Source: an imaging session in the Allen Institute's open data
# In one mouse's visual cortex, gaze helps pick the cells and rest shifts their timing

One neuron in this mouse's primary visual cortex answered a familiar photograph on 123 of 124 flashes. On another 113 flashes of the same photograph, with the mouse running at nearly the same speed, it answered only 11 times. The difference was about four degrees in the direction of the eye.

Much of the cell's apparent unreliability and fatigue came down to where the eye pointed. Many of its neighbours depended on gaze too, though far less steeply. A second influence appeared when the mouse settled into quiet rest. The local circuit then quietened during each repeated picture and fired just after it had gone.

## The circuit and the experiment

Excitatory neurons in layer 2/3 of primary visual cortex combine signals about small patches of the visual field and send the result to higher visual areas. Each responds to a particular arrangement of light and dark within its patch, its receptive field. Local inhibitory neurons keep most of them silent most of the time.

This session followed 145 such cells, 175 micrometres deep, for 75 minutes in an adult male mouse. The cells made the calcium indicator GCaMP6f, which brightens when they fire, and were imaged 31 times a second. An "event" below is a detected rise in calcium, probably a short burst of spikes. The surrounding mesh of axons and dendrites, the neuropil, gives a pooled signal from many more neurons. Its glow can mimic a small event, so "clear events" are those that stand out above it, about three quarters of the total.

The mouse had learned to lick for water when a repeating picture changed, and had seen these eight pictures in 15 earlier sessions. On this day the spout was withdrawn and it only watched. For an hour, pictures appeared for 250 ms, separated by 500 ms of grey. There were 4,612 flashes, 359 changes of picture and 193 omitted flashes. Five minutes of grey came before and after, and ten showings of a 30-second film ended the session. During running, cells began to respond 65 to 100 ms after a picture appeared.

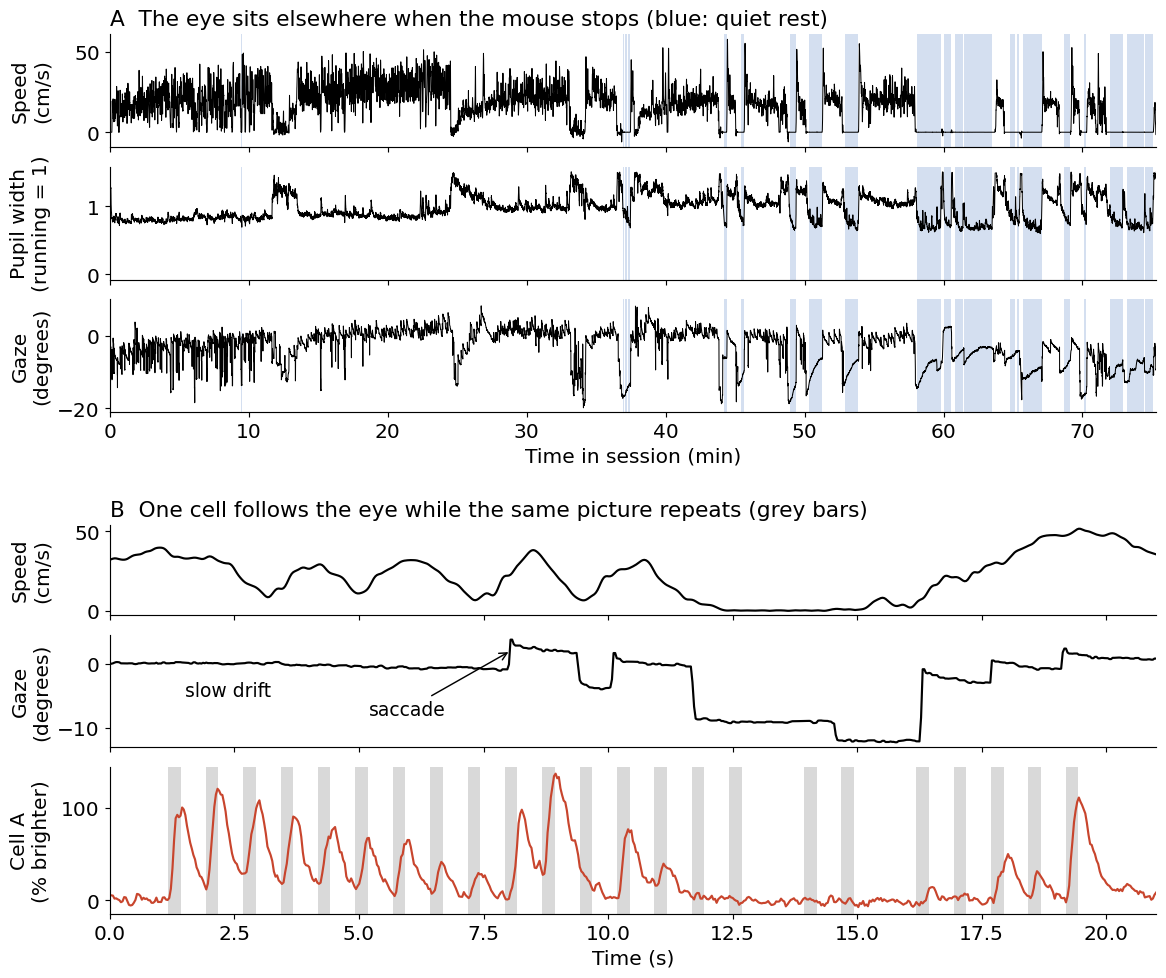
The head-fixed mouse moved among three states. It ran during 74% of the flashes, typically at 21 cm/s. During 8% it was in an alert pause, slow or stopped with a pupil 28% wider than in running. During 15%, almost all in the second half of the session, it was in quiet rest, motionless with a pupil 26% narrower.

During running the eye drifted steadily one way, at about 0.23 degrees per second. About nine times a minute it made a saccade, a quick jump, and four in five of these went against the drift. When the mouse stopped, the eye typically sat 7 to 8 degrees to one side of its running position. All angles are uncalibrated estimates from video, and the true angles may be considerably larger.

## 1. A few degrees of gaze can decide whether a cell responds

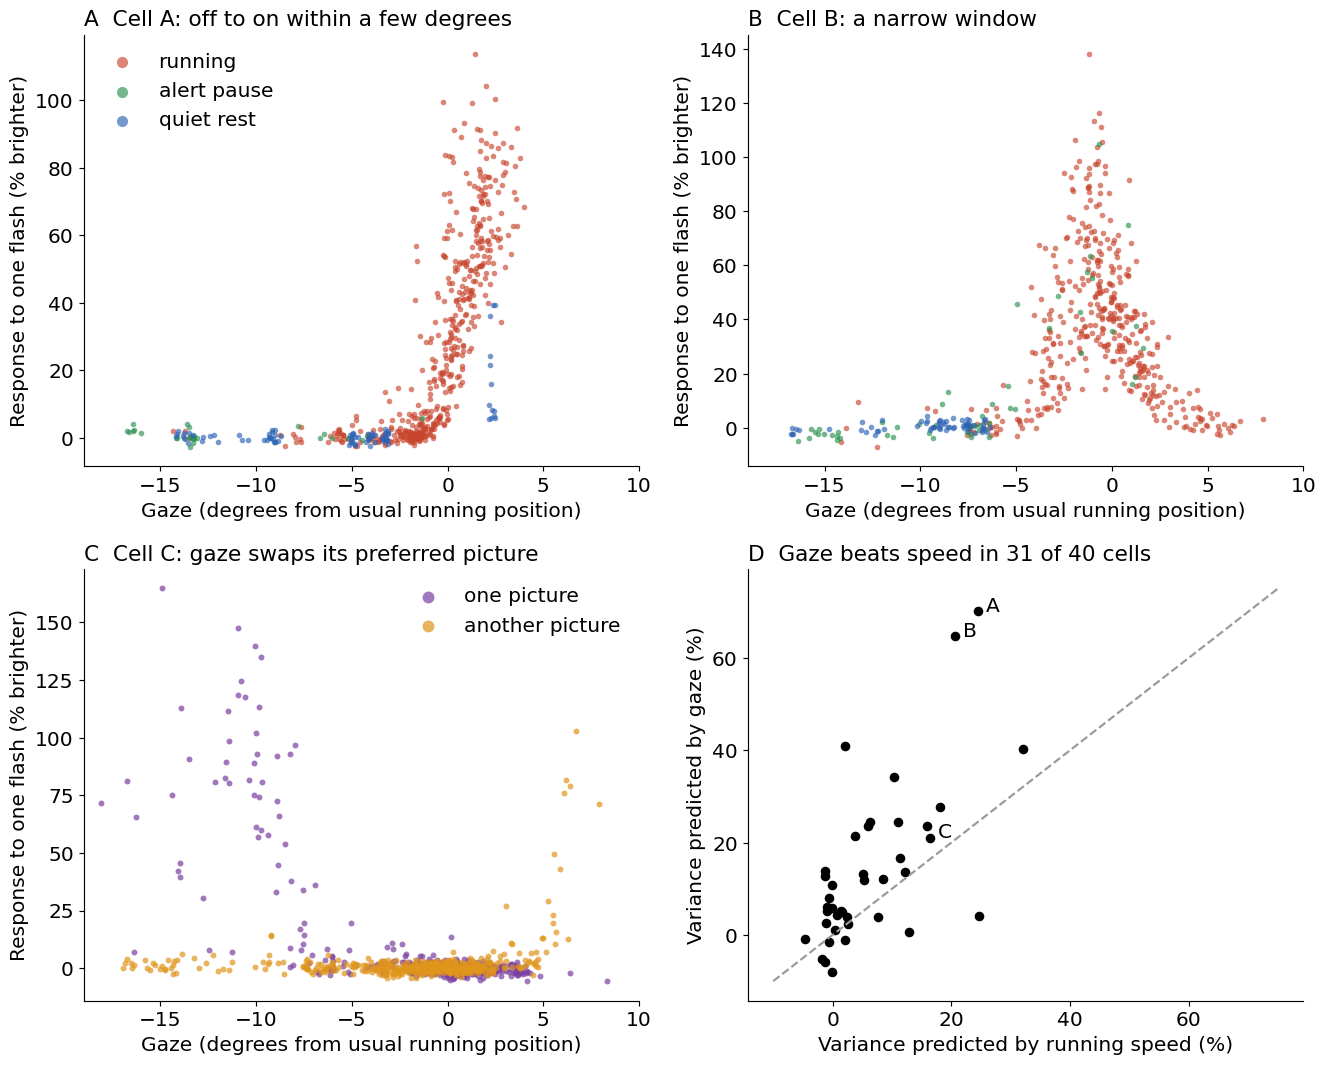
Cell A, the neuron of the opening paragraph, went from silence to full response across about four degrees. Cell B answered a different picture, and only within a window of gaze 4.5 degrees wide at half height. Horizontal eye position alone predicted 70% and 65% of the flash-to-flash variance in these two cells' brightness, judged on stretches of the session withheld from the prediction.

These were the extremes of a common but usually weak pattern. Forty cells preferred one picture and answered it at least 20 times, and 29 of them depended on gaze beyond chance. Gaze predicted a median 9% of the variance in brightness across the forty (3 to 4% for detected events), and 23% in the ten most frequent responders. Running speed predicted a median 2.5%. Pupil size, elapsed time and sideways displacement of the brain each predicted 1% or less. Within running alone, gaze still predicted about 6% and speed nothing.

Saccades provided a natural experiment. When the eye jumped between flashes of the same picture, with the mouse running before and after, a cell's gaze preference often predicted a sizeable change in its response. The response moved in the predicted direction in 79% of several hundred such cases. Predicted falls came true as often as predicted rises, so a general jolt from the saccade cannot be the explanation.

The probable mechanism is simple. Turning the eye slides the picture across the receptive field, and a cell that fires only when an edge lines up well will turn a small slide into an all-or-none change. The alternative is that a signal about eye position scales all of a cell's responses together. Cell C argues against that. With the eye far to one side, it answered one picture on 44 of 49 flashes in the active mouse, though on only a third at rest. With the eye to the other side, it ignored that picture and answered a second on 14 of 34 flashes. At the usual running gaze it answered just one of 555 flashes of the two.

The evidence is not all one way. Of six cells with gaze-dependent responses to more than one picture, four favoured a similar gaze for each, which a scaling signal could also produce. Saccades on a grey screen briefly raised activity 2.6-fold, so eye movements, or the body movements that accompany them, reach these cells even without a picture. And gaze left most shared variability unexplained: the correlation between cell B and a distant partner fell only from 0.65 to 0.58 once gaze was allowed for.

## 2. Some apparent effects of running are effects of looking

Other work shows that running increases visual responses in this cortex (for example Pakan and colleagues, eLife, 2016). Cell B looks like a perfect example. It answered its picture on 62% of flashes during running, 24% in alert pauses and 2% at rest.

But stopping also moved the eye out of cell B's window. On the 12 flashes when the mouse paused with its eye inside the window, the cell brightened by 49%, against 50% during running. On 23 flashes when the mouse ran with its eye well outside, the cell never responded. Cell C showed the opposite illusion. It seemed to dislike running, answering 4% of flashes then and 64% in alert pauses. Yet it answered all nine flashes on which the running mouse happened to look the right way.

The population's pattern for each picture also changed with gaze. A readout that learned the eight pictures at the usual running gaze identified 48% of new flashes at that gaze, where chance is 12.5%. It managed 31% when the eye was more than five degrees to the side. The information had not been lost. A readout that learned at the displaced gaze scored 52% there, and only 26% at the usual gaze. The drop was about as large when only running flashes were tested. Weeks of familiarity had thus not made this patch's description of each picture independent of eye position. Presumably later areas achieve that by pooling many such patches.

Running was also the quietest state overall, at 1.0 event per cell per minute, against 1.5 at rest and 2.4 in alert pauses. The rate during running doubled when the eye was displaced, though the mouse was also running at half speed then. Extreme gaze went with higher activity on the grey screen as well.

## 3. At rest, the circuit fires after the picture

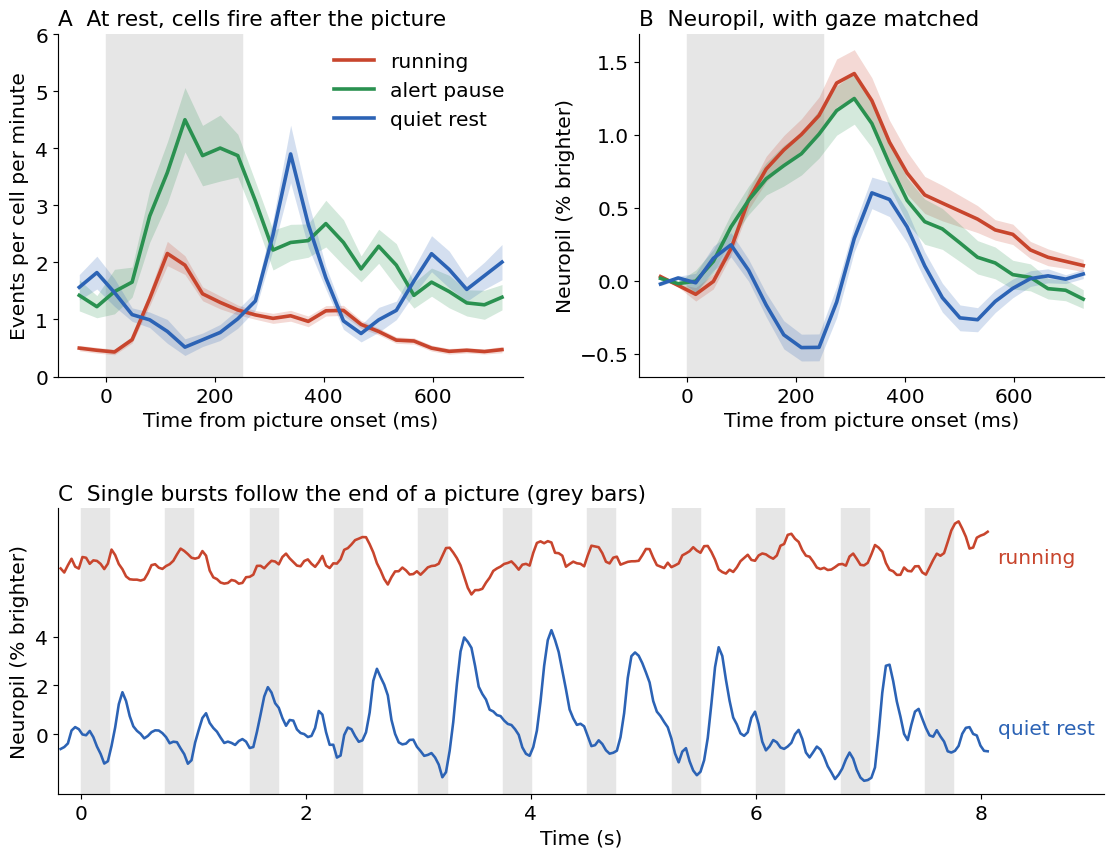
In the running or alert mouse, a picture drove activity up to a peak 110 to 150 ms after onset. In the resting mouse the same pictures drove it down, from about 1.5 events per cell per minute to 0.5. Activity then shot up to 3.9 at 340 ms, about 90 ms after the picture vanished. A weaker peak followed at 600 ms, a spacing that corresponds to roughly four cycles per second.

The period in which a direct response is expected, 65 to 290 ms after onset, takes up 30% of each flash cycle. It held 47% of events during running, 46% in alert pauses and only 18% at rest. Clear events alone showed the same shift. Of 65 cells active enough to compare, 54 shifted their firing out of this period at rest. The neuropil dipped during the picture in eight of ten rest bouts, although not in the earliest.

With the eye 5 to 12 degrees to the side in all three states, the shares were 34%, 38% and 13%, so gaze alone does not account for this. Nor does stopping, since alert pauses kept the running pattern. The shift was largely absent, at 42%, in the fifth of rest when the eye lay even further out, typically soon after a stop. In the motionless mouse the share fell from about 40% to 13% as the pupil narrowed, which points to falling arousal. Yet running with a fairly small pupil, early in the session, gave 58%. Elapsed time may contribute, but late running still gave 38%.

At matched gaze, cells that normally fired during their preferred picture kept only a fifth of their response at rest, or roughly half when compared only with late alert or running periods. Cells that normally fired in the gap after their picture kept all of theirs. Picture identity suffered too. At displaced gaze, a readout trained and tested at rest scored 34%, against 52% in the active mouse.

On single flashes the late peak could be an abrupt burst, in which the neuropil brightened by at least 2.5% within a tenth of a second. Such bursts came 16 times a minute when the resting mouse saw flashes, against about 5 in alert pauses and 0.4 during running. They came 1.3 times a minute when it rested before a grey screen. Rest and a stimulus together therefore favoured them. A typical burst included detectable events in only three of the 145 cells. The brain moved no more than usual at those moments, which argues against a motion artefact.

Electrical recordings have shown that familiar stimuli evoke oscillations near 5 Hz in mouse visual cortex, along with reduced firing at stimulus onset (Gao, Lim and Chubykin, Journal of Neuroscience, 2021). The pattern here may be a relative, though those authors describe a rhythm that also survives movement. My guess is that at low arousal a picture triggers a wave of inhibition in thalamus and cortex, followed by a rebound. Because every flash lasted 250 ms, this session cannot separate a timed rebound from a response to the picture ending.

## 4. Most adaptation takes one flash, and eye drift imitates a slower kind

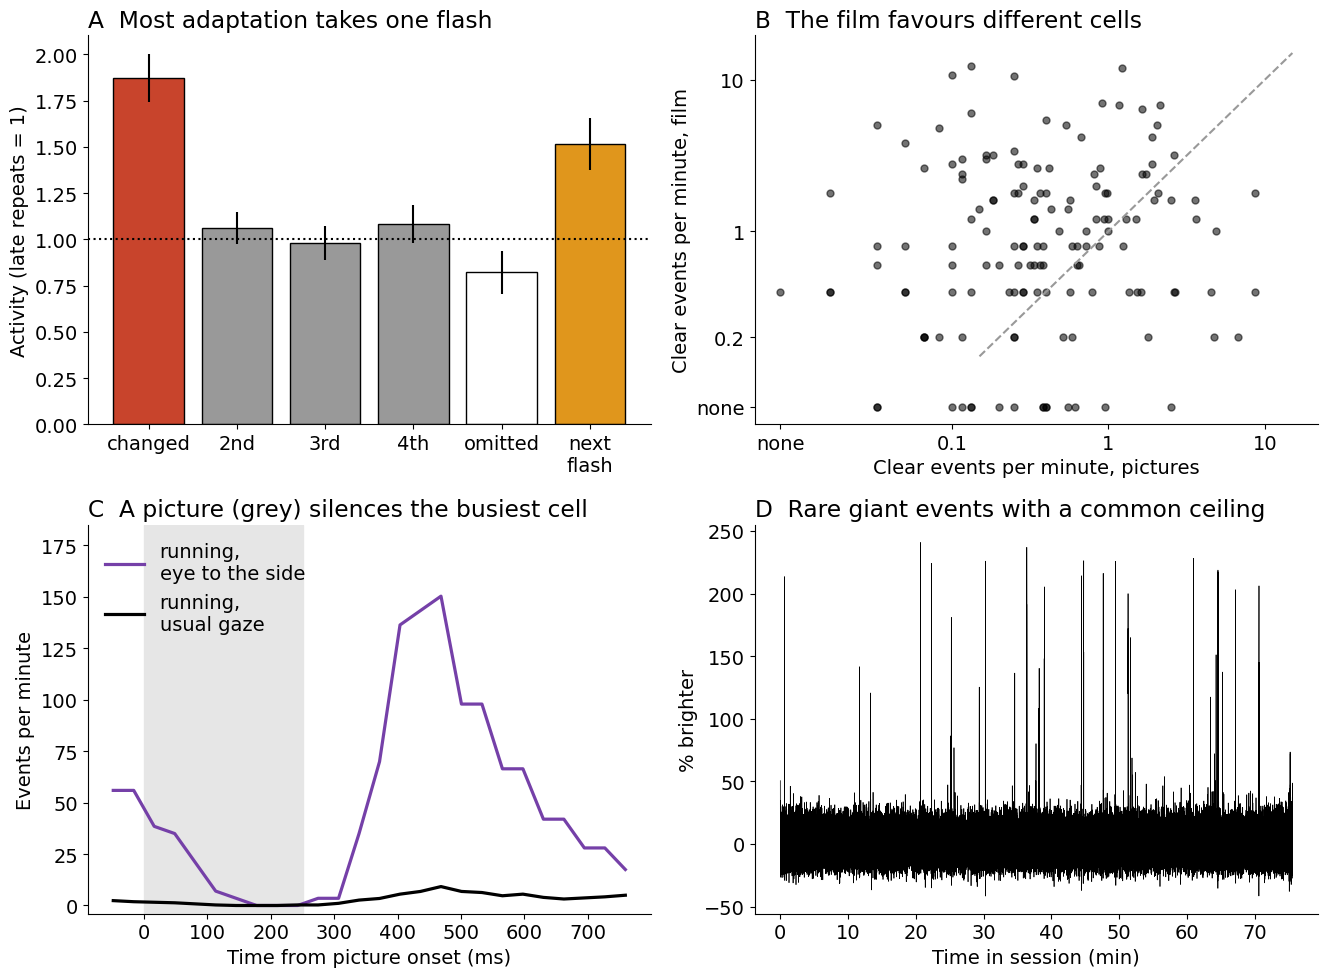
A changed picture evoked 1.9 times the activity of a late repeat, although no reward was on offer. By the second flash the ratio was 1.06, and it stayed near one thereafter. A single omitted flash restored much of the response, to 1.5 times the repeat level. The likely cause is a stimulus-specific loss of drive, such as synaptic depression, that sets in at once and partly recovers in about a second. The advantage of a changed picture was twofold during running and 1.3-fold at rest. Even at rest, though, a change broke through the suppression, drawing 2.2 events per cell per minute in the direct response period against 0.8 for repeats.

Individual cells nevertheless seemed to tire slowly. Cell A faded over successive repeats in 22 of 23 saccade-free stretches, as in the first figure. But the eye's drift was carrying it away from its best gaze, and a saccade could restore the response at once. Cell B allows a cleaner test, because its window lay in the middle of the drift's path. Its response grew over repeats in 13 of 16 stretches when the eye was drifting towards the centre of the window, and in only 4 of 16 when it was drifting away. With gaze allowed for, cell B still lost about 2% of its response per flash, so some slow adaptation remained.

Omissions themselves evoked no population response, with activity at 0.82 of the repeat level. Five cells fired more than usual during omissions, but all five ordinarily avoided firing during pictures. A longer release from suppression would explain them without any signal of surprise. In earlier work on this task, activity that builds up before an expected picture was common in VIP inhibitory neurons and rare in excitatory ones (Garrett and colleagues, eLife, 2020). The mouse did register the gaps: when running, it slowed by 2.7 cm/s after an omission, against 0.2 cm/s after an ordinary flash.

## 5. Most cells are nearly silent, yet respond to something

An average flash and its following gap drew events from 1.8 of the 145 cells, and a third of flashes drew none. The median cell produced 0.6 events a minute, and the median event was a 23% brightening. Five cells supplied 27% of all activity during the hour. Seventy cells preferred some pictures to others, yet the typical one answered its favourite on just 4% of flashes. Only six cells answered more than a quarter of the time.

The film roughly doubled activity, taking the median cell from 0.4 to 0.8 clear events a minute. After the first showing, the mean rate was about 2.5 times that for pictures during running, but only 1.3 times at rest. Even the film's abrupt start recruited a minority. In its first second the neuropil brightened by 13%, yet only about 20 cells rose clearly above that glow, against about 10 for the session's first picture. A cell's activity during pictures said little about its activity during the film, with a rank correlation below 0.2.

About 45 cells showed neither a picture preference nor any timing relative to the flashes, but a third of these fired at repeatable moments in the film. That leaves about 30 cells, a fifth, with no demonstrable response, or 18 to 39 depending on how strictly a response is defined. Cell C suggests one reason: had the eye never strayed, it would have seemed blind to both of its pictures. Eight still images at one habitual gaze offer a selective neuron very few chances of a match. Familiarity is also known to lower excitatory activity in this task (Garrett and colleagues, 2020), but its contribution cannot be measured here.

## 6. Two unusual cells

The most active cell in the field was one that pictures switched off. Only 2% of its events fell in the direct response period. It stopped within about 100 ms of onset and resumed about 150 ms after the picture ended, probably because the pictures recruited local inhibition. It was no steady signal of a blank screen, however. It produced 52 events a minute on the opening grey screen but only 9 on the closing one, and omissions did not raise its activity. During running it gave 3 events a minute at the usual gaze and 49 with the eye to the side, as many as in alert pauses. It fired hardest just after the eye jumped that way, which happened as the mouse braked, so either movement could be its drive.

Another was almost silent apart from rare, enormous events. Some fourteen times it brightened by 200 to 240%, for 0.6 to 1.5 seconds, and it never went higher. About a dozen other events exceeded 100%. It had no preferred picture, and the neuropil stayed at its usual level during these events. The common ceiling suggests a long burst or a dendritic calcium plateau that saturates the indicator. Its outline was small, so it may be the dendrite of a deeper neuron passing through the plane.

## How far this reaches

These results come from one field in one mouse. Gaze and state were observed, never controlled, and rest came mostly late in the session. The receptive fields were not mapped, so the sliding of the picture across them remains an inference. Some outlines may be dendrites or duplicates, and many single spikes and wholly silent cells will have been missed.

Within those limits, two influences that usually travel together came apart here. When this mouse stopped, its eye moved, and different neurons took over the description of the same picture. When it went on to rest quietly, the circuit's main response moved from the picture's arrival to just after its departure.

